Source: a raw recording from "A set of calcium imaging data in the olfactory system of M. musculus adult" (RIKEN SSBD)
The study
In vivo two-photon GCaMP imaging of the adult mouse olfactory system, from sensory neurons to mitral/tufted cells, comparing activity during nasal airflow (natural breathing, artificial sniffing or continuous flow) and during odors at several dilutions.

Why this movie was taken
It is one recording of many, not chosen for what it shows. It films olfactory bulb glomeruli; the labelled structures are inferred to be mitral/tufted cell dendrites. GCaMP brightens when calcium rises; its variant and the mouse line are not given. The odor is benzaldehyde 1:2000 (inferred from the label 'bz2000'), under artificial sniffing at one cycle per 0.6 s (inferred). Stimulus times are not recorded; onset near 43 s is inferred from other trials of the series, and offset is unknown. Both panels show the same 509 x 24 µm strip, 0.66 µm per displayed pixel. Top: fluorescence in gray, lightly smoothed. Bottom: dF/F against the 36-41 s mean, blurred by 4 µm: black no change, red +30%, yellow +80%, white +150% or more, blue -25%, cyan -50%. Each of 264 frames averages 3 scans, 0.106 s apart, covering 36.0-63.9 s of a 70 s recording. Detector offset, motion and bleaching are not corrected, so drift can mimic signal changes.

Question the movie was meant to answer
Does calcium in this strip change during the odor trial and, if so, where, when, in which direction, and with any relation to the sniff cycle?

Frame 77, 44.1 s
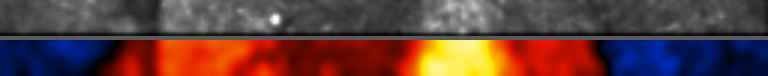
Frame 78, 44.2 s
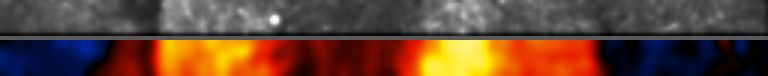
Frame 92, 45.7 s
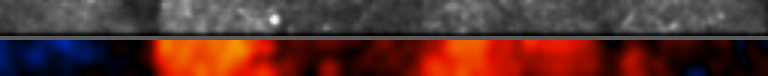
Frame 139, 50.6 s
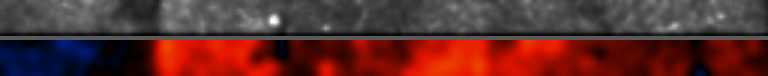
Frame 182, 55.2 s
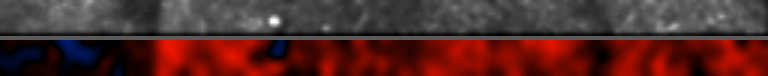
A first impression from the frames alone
Odor separates the sniff phases of two territories that pulsed together before it. Frames, as measured in the notes: strongest lobe and outer neuropil crest together before odor, but during odor the lobe leads by about 0.15 s over many sniffs, with the gap-to-spot neuropil between. The images show alternating states: lobe high and outer neuropil low at 51.9 and 54.2 s, the reverse at 51.1 s. In an airflow-only trial they stayed together. Established: glomeruli differ in sniff phase, and stronger odor input can advance firing. Inference: odor adds a time code on top of the airflow rhythm.

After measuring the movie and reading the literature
Odor pulls two sniff-locked bulb regions out of step
In one recording of one mouse, two patches of the smell center that pulsed together with each puff of air fell a quarter of a cycle (about 0.15 s) apart in all 19 odor sniffs, and did not do so when only the airflow was raised.

Missing tests come first. There is no airflow trace, no second odor trial and no cell-level imaging, so cause and coding cannot be settled. What follows is one odor trial and one air-only trial of one strip.

The animal received about one artificial sniff per 0.6 s (1.67 Hz in the data), and much of the strip brightens with each. The lobe and the outer neuropil crest together before odor: the lobe leads by more than 75 ms in 0 of 11 sniffs. With benzaldehyde it does so in 19 of 19, and in 0 of 19 when only airflow rises. The mean lead goes from +3 ms [-7, 15] to +152 ms [145, 159], a quarter of a sniff. All 8 lobe tiles show it and none of 18 outer tiles does. Afterward 4 of 12 sniffs still show it, but the lobe's rhythm is then too weak to judge.

Processing did not make it. Simulated signals with equal phases, averaged over 3 scans and detrended, gave at most 20 ms. Top and bottom rows agree, and sniff-rate motion is at most 0.3 pixel. Focus could not be measured.

Several measurements narrow the story. Airflow alone moved the lead by about 33 ms, from -29 to +4 ms. The strip was never wholly in phase: a mid region led in both trials. Against an extrapolated clock the lobe is earlier in 19 of 19 odor sniffs (median 95 ms) and outer is later in 19 of 19 (70 ms), but so are midR (52 ms) and gap-to-spot (56 ms), which are excited and show no dip. Air alone delays outer in 18 of 19 sniffs, by 21 ms. A small shift of the unrecorded sniff clock could therefore account for the common delay. Outer does darken to -15% at odor onset, yet the left bright region darkens too. Inhibition as the cause of the delay is a guess.

The best account is that odor adds a strong early excitation to the lobe, which swamps its weak air-driven rhythm. Adding an early component to the old one reproduces its phase, and the lead persists while the response adapts. A mix of odor-driven dendrites and air-driven haze within the lobe would look the same.

Phase advance of excited mitral cells under odor is known; the nearest paper opened is PMC7378796. The probable source, Iwata et al. 2017, is titled for phase coding of odor identity and could not be read. The split is real in this recording, and most likely an example of what the experiment was built to show. That it carries a time code is not shown.

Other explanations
1. Two sources inside the lobe region, odor-driven dendrites plus airflow-driven haze from out-of-focus tissue or neighbors (about 20%). Vector addition fits equally well. Uniformity of the 8 tiles does not exclude it.

2. The sniff clock itself shifts by 50-70 ms at odor onset, for instance through valve switching. This would explain the common delay of outer, midR and gap-to-spot (each 19 of 19 sniffs) and cannot be excluded without a trace; about 40% for the common delay. It cannot produce the lobe-outer split (<2%).

3. Faster airflow with odor: explains perhaps 20-40 ms of the common delay and up to about 33 ms of the lead, as in the air-only trial; about 4% for the whole 150 ms.

4. Averaging of 3 scans, detrending or scan timing (<2%). A simulation with equal true phases, 3-scan averaging and a decaying onset gave a mean false lead of 0.4 ms, at most 20 ms in 500 runs. Top and bottom rows agree (3 to 141 and 4 to 154 ms).

5. Pre-odor noise hiding an existing lag (<2%): 0 of 11 sniffs, R 0.98.

6. Motion or focus (about 2%). Sniff-rate movement is at most 0.3 px; a 1.3 px y shift appears by odor and remains afterward. Focus cannot be measured.

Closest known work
Nearest opened: PMC7378796 (passages). Sniff-locking of sensory axons and mitral/tufted cells without odor; states that mitral cells use phase advance in excitatory odor responses as excitation overcomes baseline inhibition, citing Fukunaga 2012. Same: odor advances excited output neurons. Differs: cells, not neighboring territories of one strip. Left as new: only the description of this pair of territories with its air-only control, and possibly the opposite shift of the less-driven one. It also says Iwata et al. described phase advance with higher frequency of artificial airflow.

Iwata et al. 2017 (not opened; not found in PMC): probable source, same preparation and topic; overlap unknown.

PMC6597857 (opened in passages): artificial inhalation, two-photon imaging; suppression, also to clean air, and feed-forward inhibition suggested behind long latencies. Differs: single inhalations.

PMC3027679 (passages): nasal flow rate reshapes odor responses in rat; spikes and field potentials.

PMC3610170 (passages): airflow-related mitral/tufted fluorescence in clean air; no phase split in the passages read.

PMC3432043 (passages): odor influences respiration-related membrane oscillations in rat mitral/tufted cells.

PMC8578712 (passages): latencies of glutamate input during inhalation under receptor blockers; no air-to-odor phase comparison in those passages.

PMC7485133 (passages): review; tufted cells fire earlier in the sniff than mitral cells. Differs: no odor-induced split of glomeruli.

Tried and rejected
Display artefact: color panel 150 ms, gray panel 152 ms. Repeated frames: minimum difference 4.1 against mean 5.3; saturation 0.05%. Scan order, averaging and detrending: rejected. Lag set by instantaneous response size: rejected. Own earlier statement that only outer dips at onset: wrong, the left bright region falls too. Own earlier statement that airflow leaves the lead unchanged: narrowed, it moves by about 33 ms. Return after odor: undecided, lobe rhythm too weak.

